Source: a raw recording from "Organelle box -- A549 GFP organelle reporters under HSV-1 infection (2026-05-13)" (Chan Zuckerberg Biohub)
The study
Live A549 human lung adenocarcinoma cells, each well carrying one GFP-tagged organelle marker, were left uninfected or infected with mCherry-tagged herpes simplex virus 1 (HSV-1) at MOI 3 and imaged by spinning-disk confocal every 3 h. The collection pairs organelle, label-free, DNA and virus signals in the same fields.

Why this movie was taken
It is one of 9 uninfected control fields (well A4) for the VPS35 marker; 15 fields of another well (B4) were infected. Nobody chose it for what it shows. Four panels show one field: top left, GFP-VPS35 (retromer / endosomes), a maximum projection that may not span the cells' whole depth; top right, label-free phase reconstructed from brightfield, one plane; bottom left, the mCherry channel used for the virus, one plane; bottom right, Hoechst (DNA), one plane. There are only 8 frames, at 0, 3, 6, 9, 12, 15, 18 and 21 h after virus was added to the infected wells; cells can move, divide or detach unseen between frames. Scale 0.352 µm per pixel. Fluorescence is shown at fixed contrast with gamma 0.7, and the brightest parts can saturate. Bleaching, drift and focus are uncorrected. Fields of one well may overlap and are not independent replicates.

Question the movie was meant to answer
Without virus, do the VPS35 signal, cell shape, cell number and nuclei change over 21 h, and how, as a baseline for the infected wells?

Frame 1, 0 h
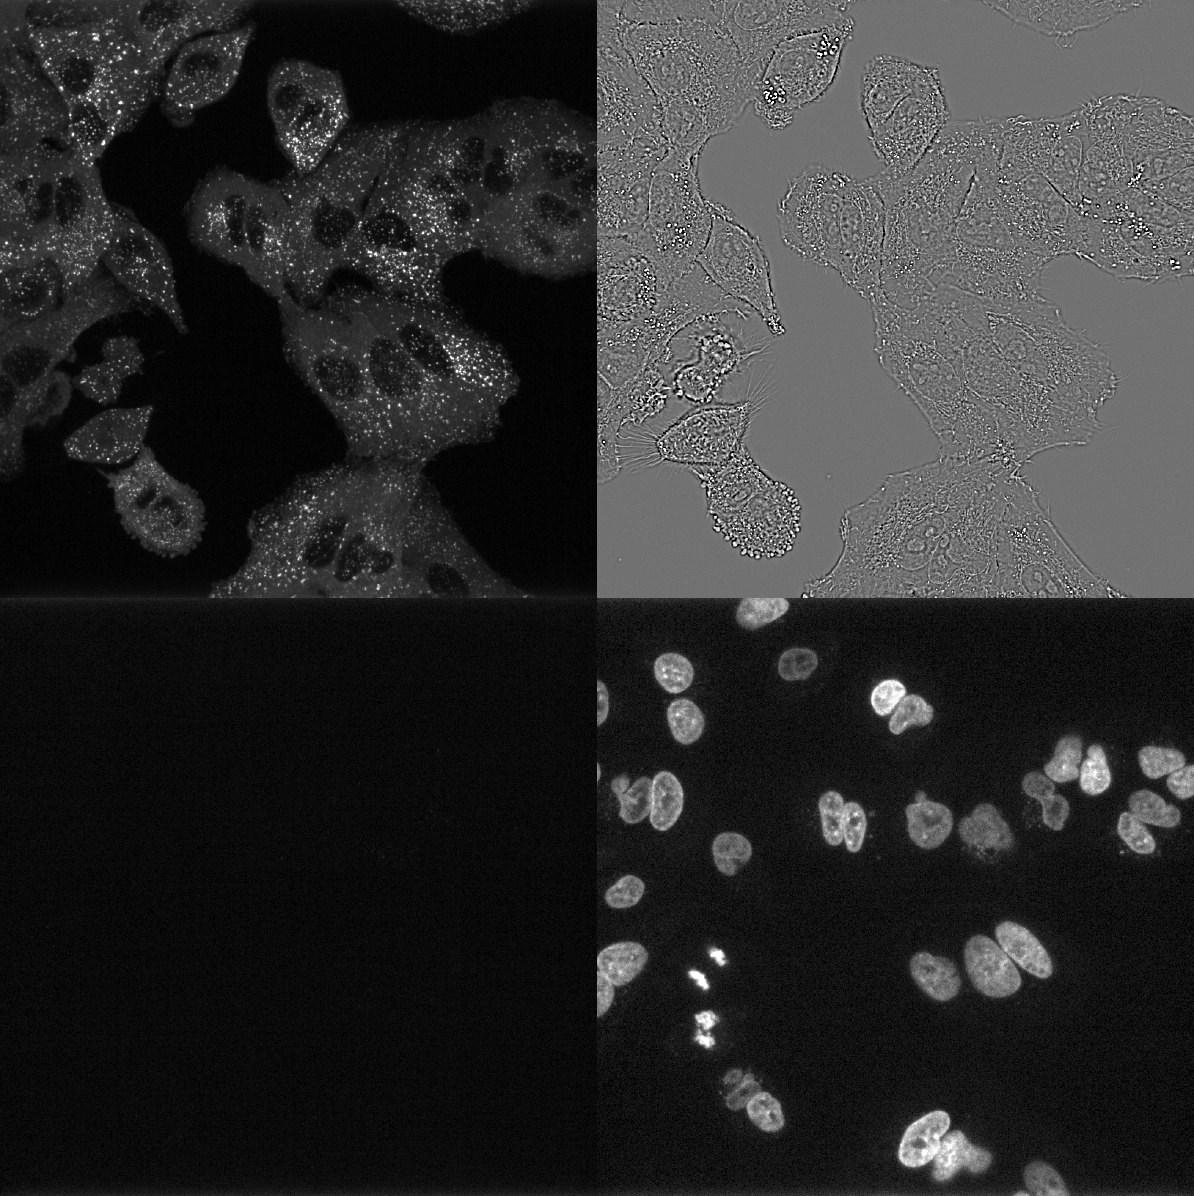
These are A549 lung adenocarcinoma cells, an epithelial line that grows in flat, cohesive islands. VPS35 is a core subunit of retromer, which cycles between cytosol and endosomes and helps sort cargo there, sending receptors back to the trans-Golgi network or plasma membrane instead of to lysosomes. GFP puncta therefore report mainly retromer-bearing endosomes, and the haze probably reports the cytosolic pool. HSV-1 is known to draw on host membrane traffic; this uninfected well asks how much the cells change without it.

At the start, most cells are spread and attached, with broad lamellae and open ground between islands, so cells cover only about 55% of the field. VPS35 puncta fill the cytoplasm, crowd beside some nuclei, and are excluded from the nuclei. The mCherry channel is blank, as expected without virus. About 33 nuclei are in interphase, but several are lobed or have small satellite bodies, suggesting pre-existing segregation errors.

Two neighbouring small cells each contain a pair of compact, intensely Hoechst-stained chromatin masses. With the retraction fibres around them, this suggests anaphase or telophase, so the population is probably cycling. Apoptotic condensation remains possible, particularly in the upper cell, which looks rough and irregular; the next frame should help decide.

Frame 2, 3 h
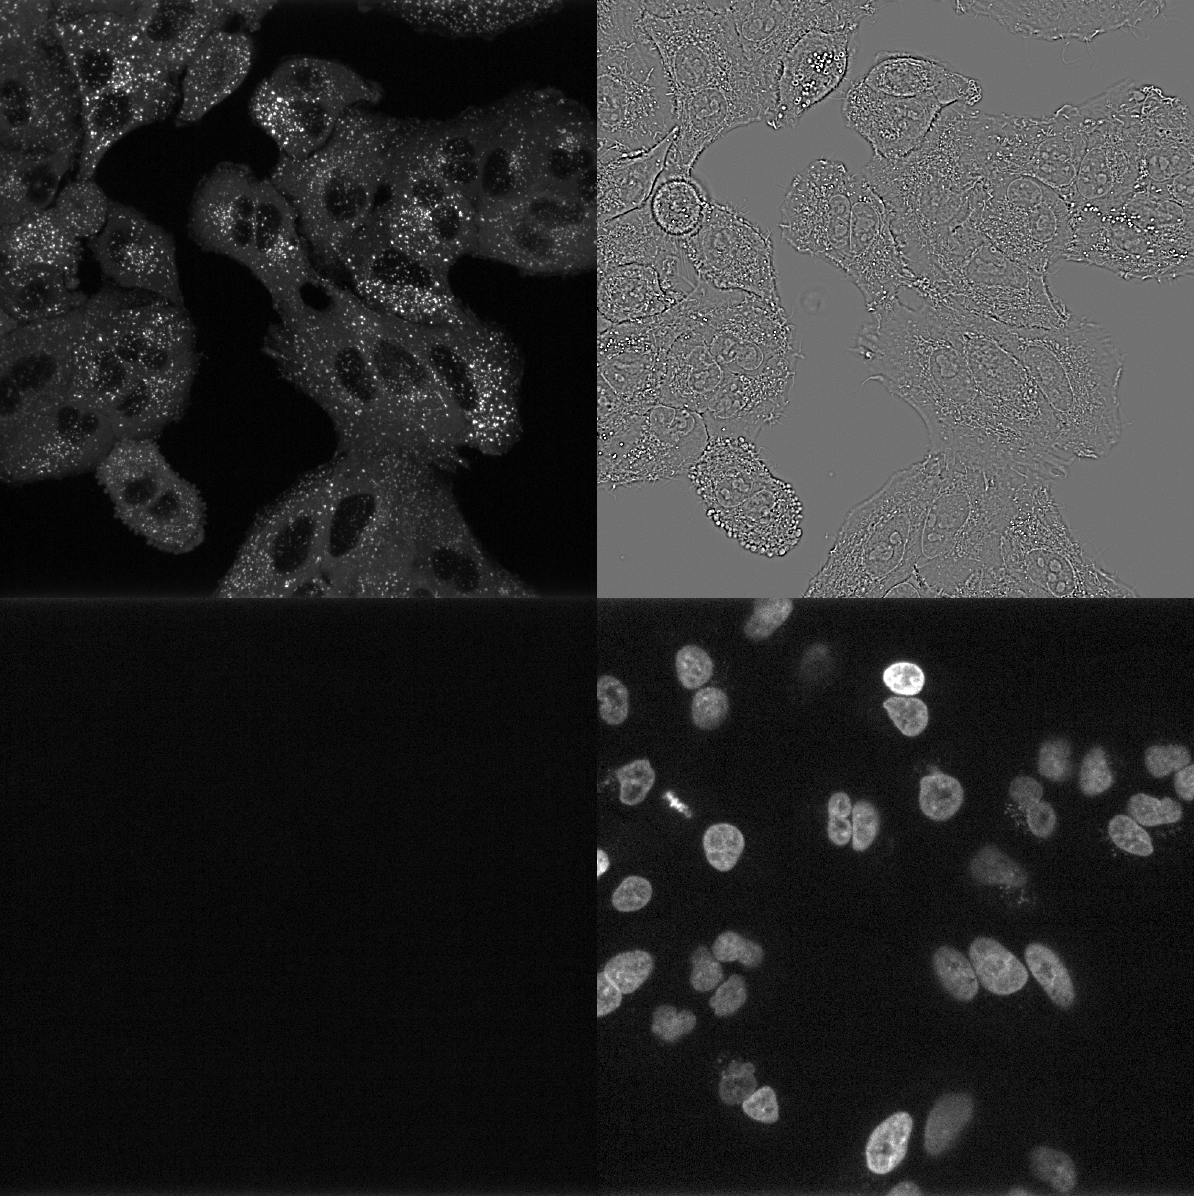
The two small cells have most likely finished dividing, which argues against the apoptosis left open at 0 h. Where their paired condensed chromatin lay, there are now four decondensed, somewhat lobed nuclei in flat cells. This fits four daughters in early G1, though the link between frames is inferred. The retraction fibres are gone and the daughters have probably respread, re-forming adhesions and lamellae over formerly open ground. VPS35 puncta are scattered through their cytoplasm, so retromer endosomes persist after division.

Higher in the same island, another cell has entered mitosis: it has rounded up around a narrow, dense chromatin bar, a metaphase plate seen edge-on. It probably came from one of two adjacent interphase nuclei there at 0 h. The uninfected population is therefore cycling, and rounding here is not a sign of damage.

Elsewhere islands shift modestly and VPS35 stays punctate. The granular, blebbed cell at the island's lower edge is still attached and keeps both nuclei, so blebbing has not led to detachment so far. The mCherry channel remains blank.

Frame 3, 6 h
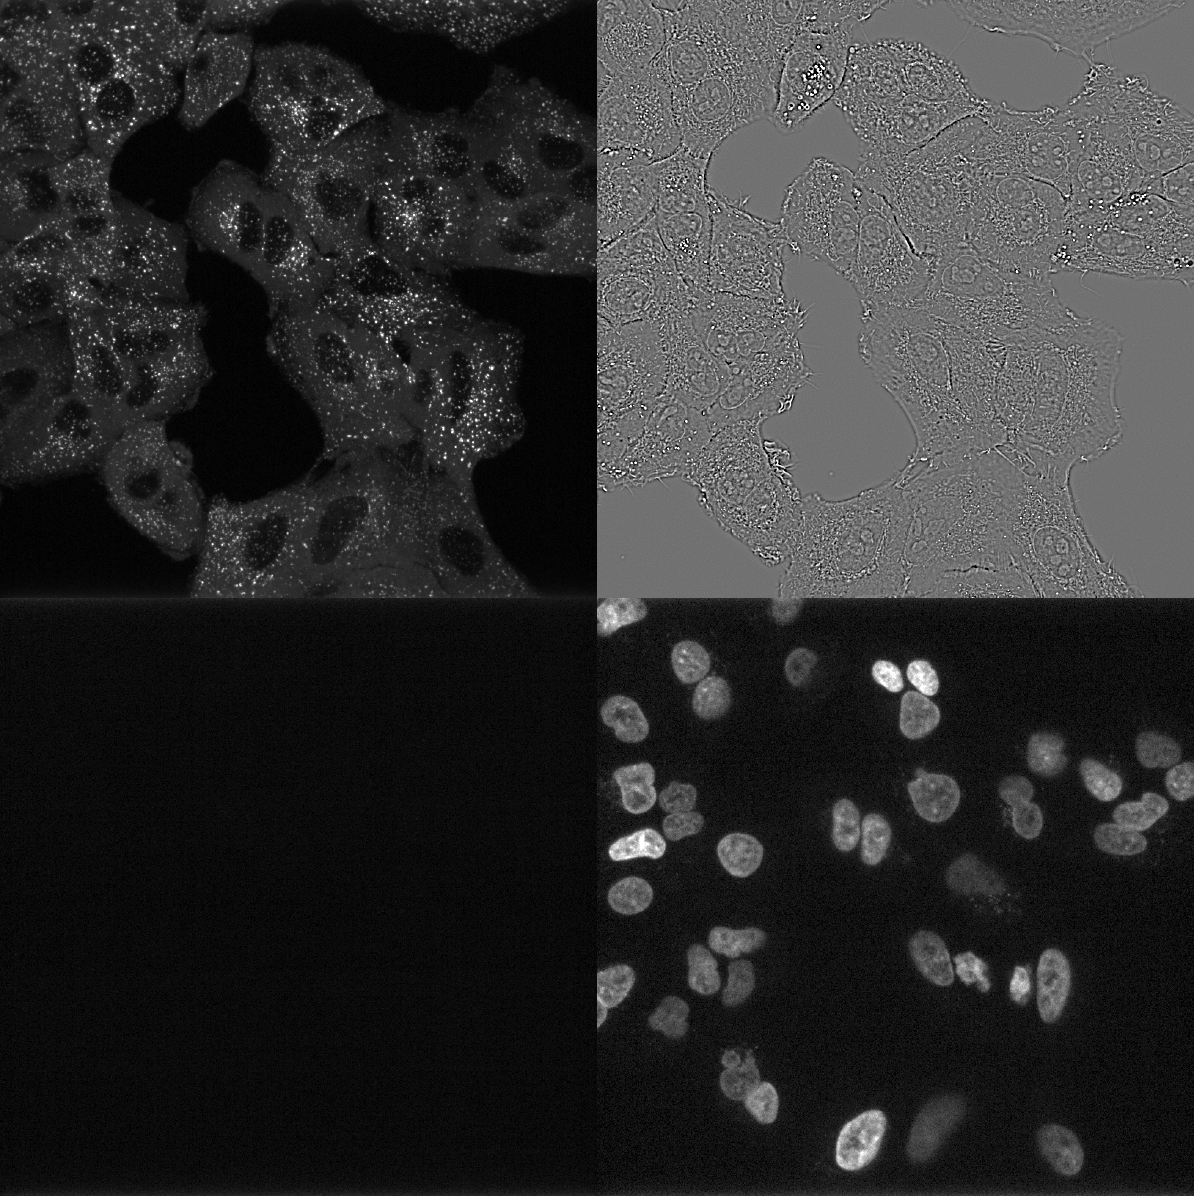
Three more divisions have probably been completed, so the uninfected island is still proliferating. The metaphase plate seen at 3 h is gone, replaced by two small, paired nuclei in flat neighbouring cytoplasm. The intensely Hoechst-stained nucleus in the upper island is now two smaller nuclei. It may have been in G2 at 3 h, but both daughters are still brighter than their neighbours, so its staining probably reflects that cell's dye load or nuclear thickness as well as its cycle stage; A549 cells are known to differ in Hoechst efflux and DNA content (PMC5113006). The middle of three elongated nuclei in the central island has likewise given way to two small, dense, lumpy ones about 18 µm apart. Their still-compact chromatin suggests very recent mitotic exit. That cell must have rounded and respread unseen.

The islands are also joining up: lamellae have advanced so that the left island meets the central and lower ones, narrowing the open ground. The blebbed cell has flattened and lost most of its blebs, except along one flank, suggesting recovery rather than death, though its nucleus still carries a satellite body.

VPS35 remains punctate, including around the new nuclei, so retromer endosomes persist through this growth. The mCherry channel stays blank.

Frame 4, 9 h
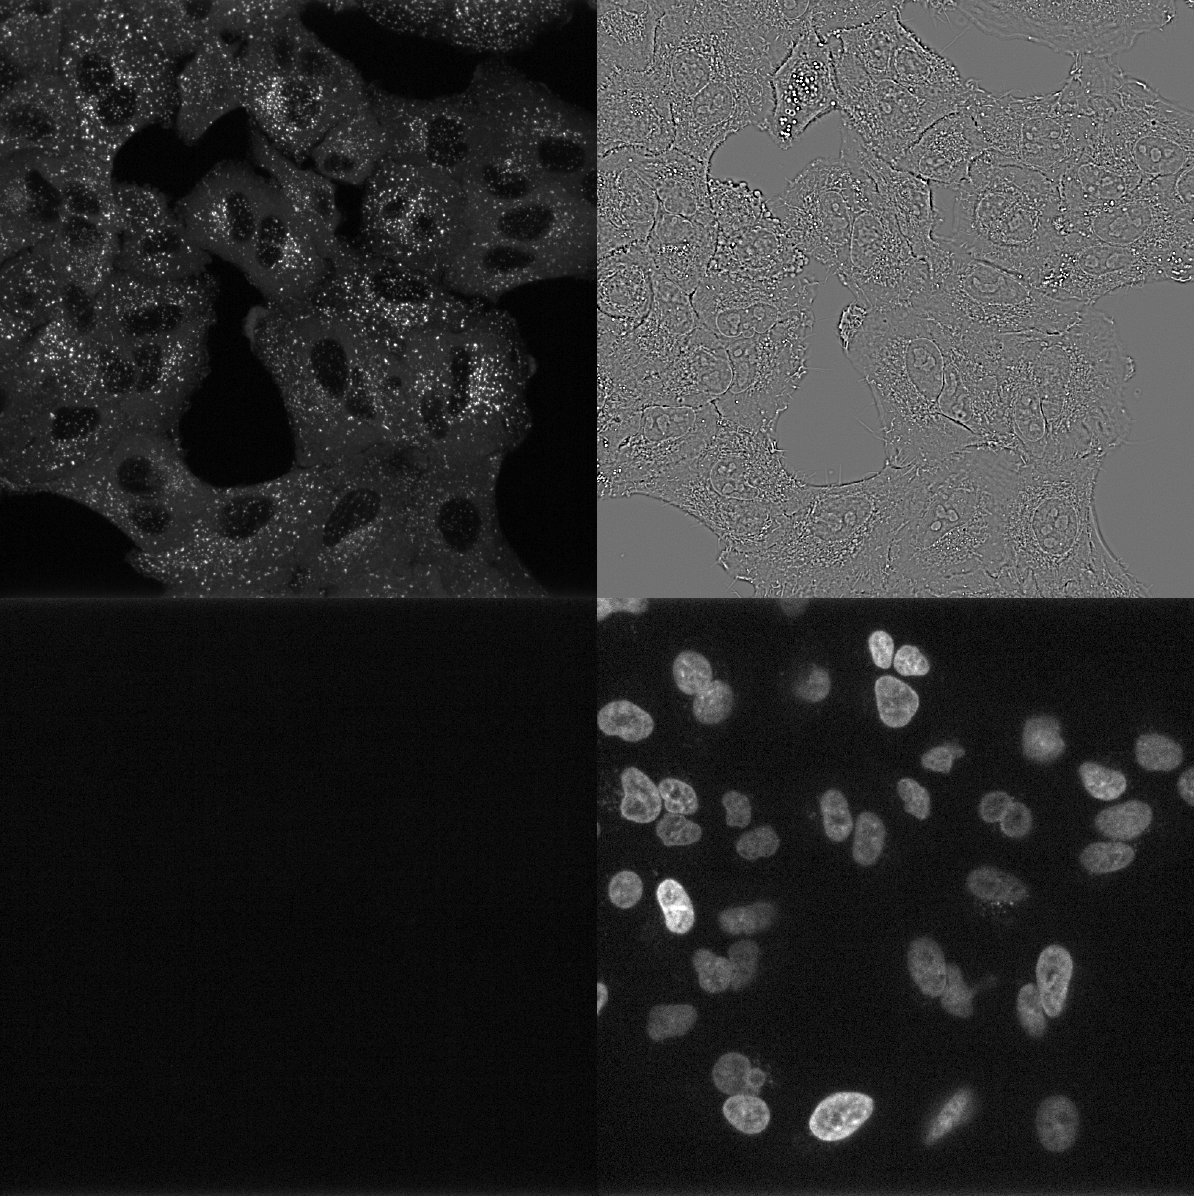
Two further divisions have probably been completed, so cycling continues without virus. In the left island a single round nucleus is replaced by two small ones; the cells around them have rough, blebbed margins, as expected if they are still respreading. In the upper central island, the large nucleus with a small bump has given way to two small, irregular nuclei, and a gap with retraction fibres has opened in the sheet beside them, probably left by mitotic rounding.

The dense, lumpy pair from 6 h has decondensed and grown and now lies about 27 µm apart, supporting recent mitotic exit. One daughter nucleus has a faint tail directed toward its sister, possibly the remnant of a chromatin bridge.

Lamellae have bridged the channel between left and central islands, splitting it in two, and the formerly blebbed cell is now flat and integrated, supporting recovery. One upper cell is packed with small refractile bodies, each only a micrometre or two across. It has carried them since 0 h, so they are not a new injury; lipid droplets are likely, since cultured A549 cells form lipid inclusions (PMC5085087), though other storage bodies are possible. VPS35 stays punctate and mCherry blank.

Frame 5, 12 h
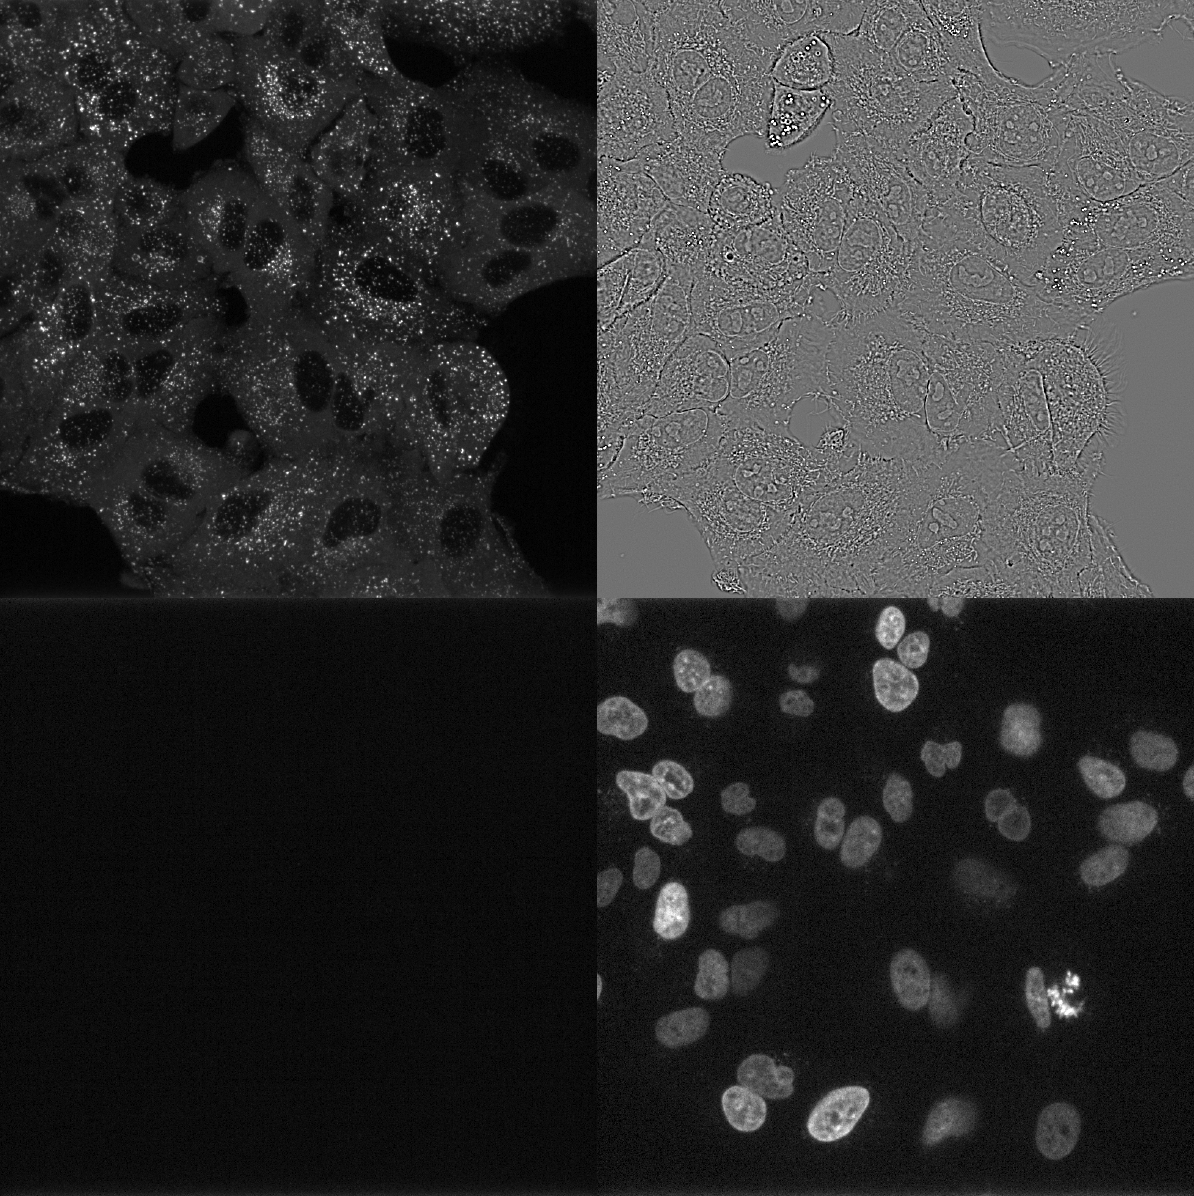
The uninfected cells are still cycling, and one has entered mitosis at the central island's free edge. It has pulled in its broad lamella and rounded up, leaving a fringe of retraction fibres. The larger of two adjacent nuclei has become bright, clumped chromatin in an open ring, as in prometaphase. VPS35 puncta, clustered beside that nucleus at 9 h, now scatter through the cell, probably because the interphase microtubules that gather endosomes have been remodelled. The neighbour's nucleus is narrower, possibly squeezed by the rounding.

Two more divisions have probably finished: a round nucleus at the left edge gave way to two small ones, and the cell with refractile bodies is now two compact cells, each with a small nucleus. The bodies therefore did not block division, and they look unequally shared, with most in the daughter nearer the open gap.

The blebbed daughters in the left island have smoothed, and the gap with retraction fibres has closed, supporting post-mitotic respreading. The left and central islands have joined further, leaving a small hole. mCherry stays blank.

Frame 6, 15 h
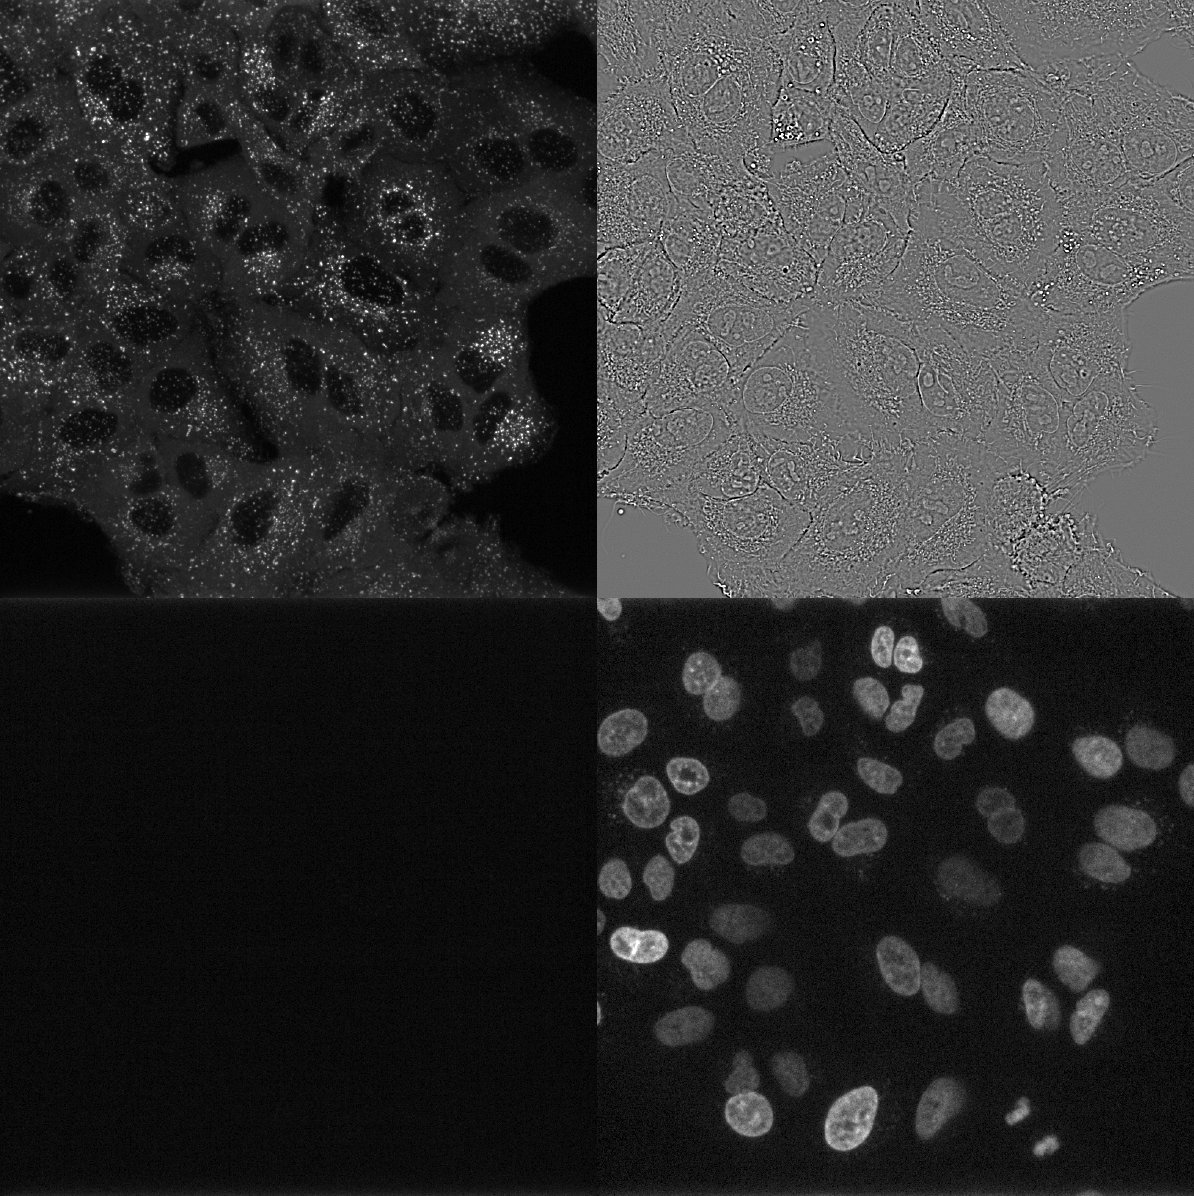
Division remains the main change in this uninfected well. The prometaphase cell has probably divided, because two nuclei now lie beside the old neighbour's in flat cells extending past the former edge. VPS35 puncta have gathered again into a dense cluster beside each presumed daughter nucleus, probably because interphase microtubules have re-formed, which supports reversible mitotic scattering. The neighbour's nucleus now shows a narrow bright part against a dimmer, broader part, so a lobe or an overlapping nucleus is as likely as release from squeezing.

At the island's lower edge, a spread interphase cell has entered mitosis and reached late anaphase or telophase: two compact chromatin masses lie about 15 µm apart inside rough, blebbing cytoplasm. Blebbing here fits cytokinesis. Its VPS35 puncta are few and faint, but they were already fine and sparse before mitosis at 12 h.

Two more divisions are likely, one where the large upper nucleus became two and one where the lobed, satellite-bearing nucleus of the formerly blebbed cell gave way to two. Neither the earlier blebbing nor the nuclear defect prevented that division. A bright bilobed nucleus on the left could be folded or two touching nuclei.

The daughters of the cell with refractile bodies have flattened, helping close the upper gap to a slit, while the lower hole has narrowed to a VPS35-poor cleft or thin lamella. mCherry stays blank.

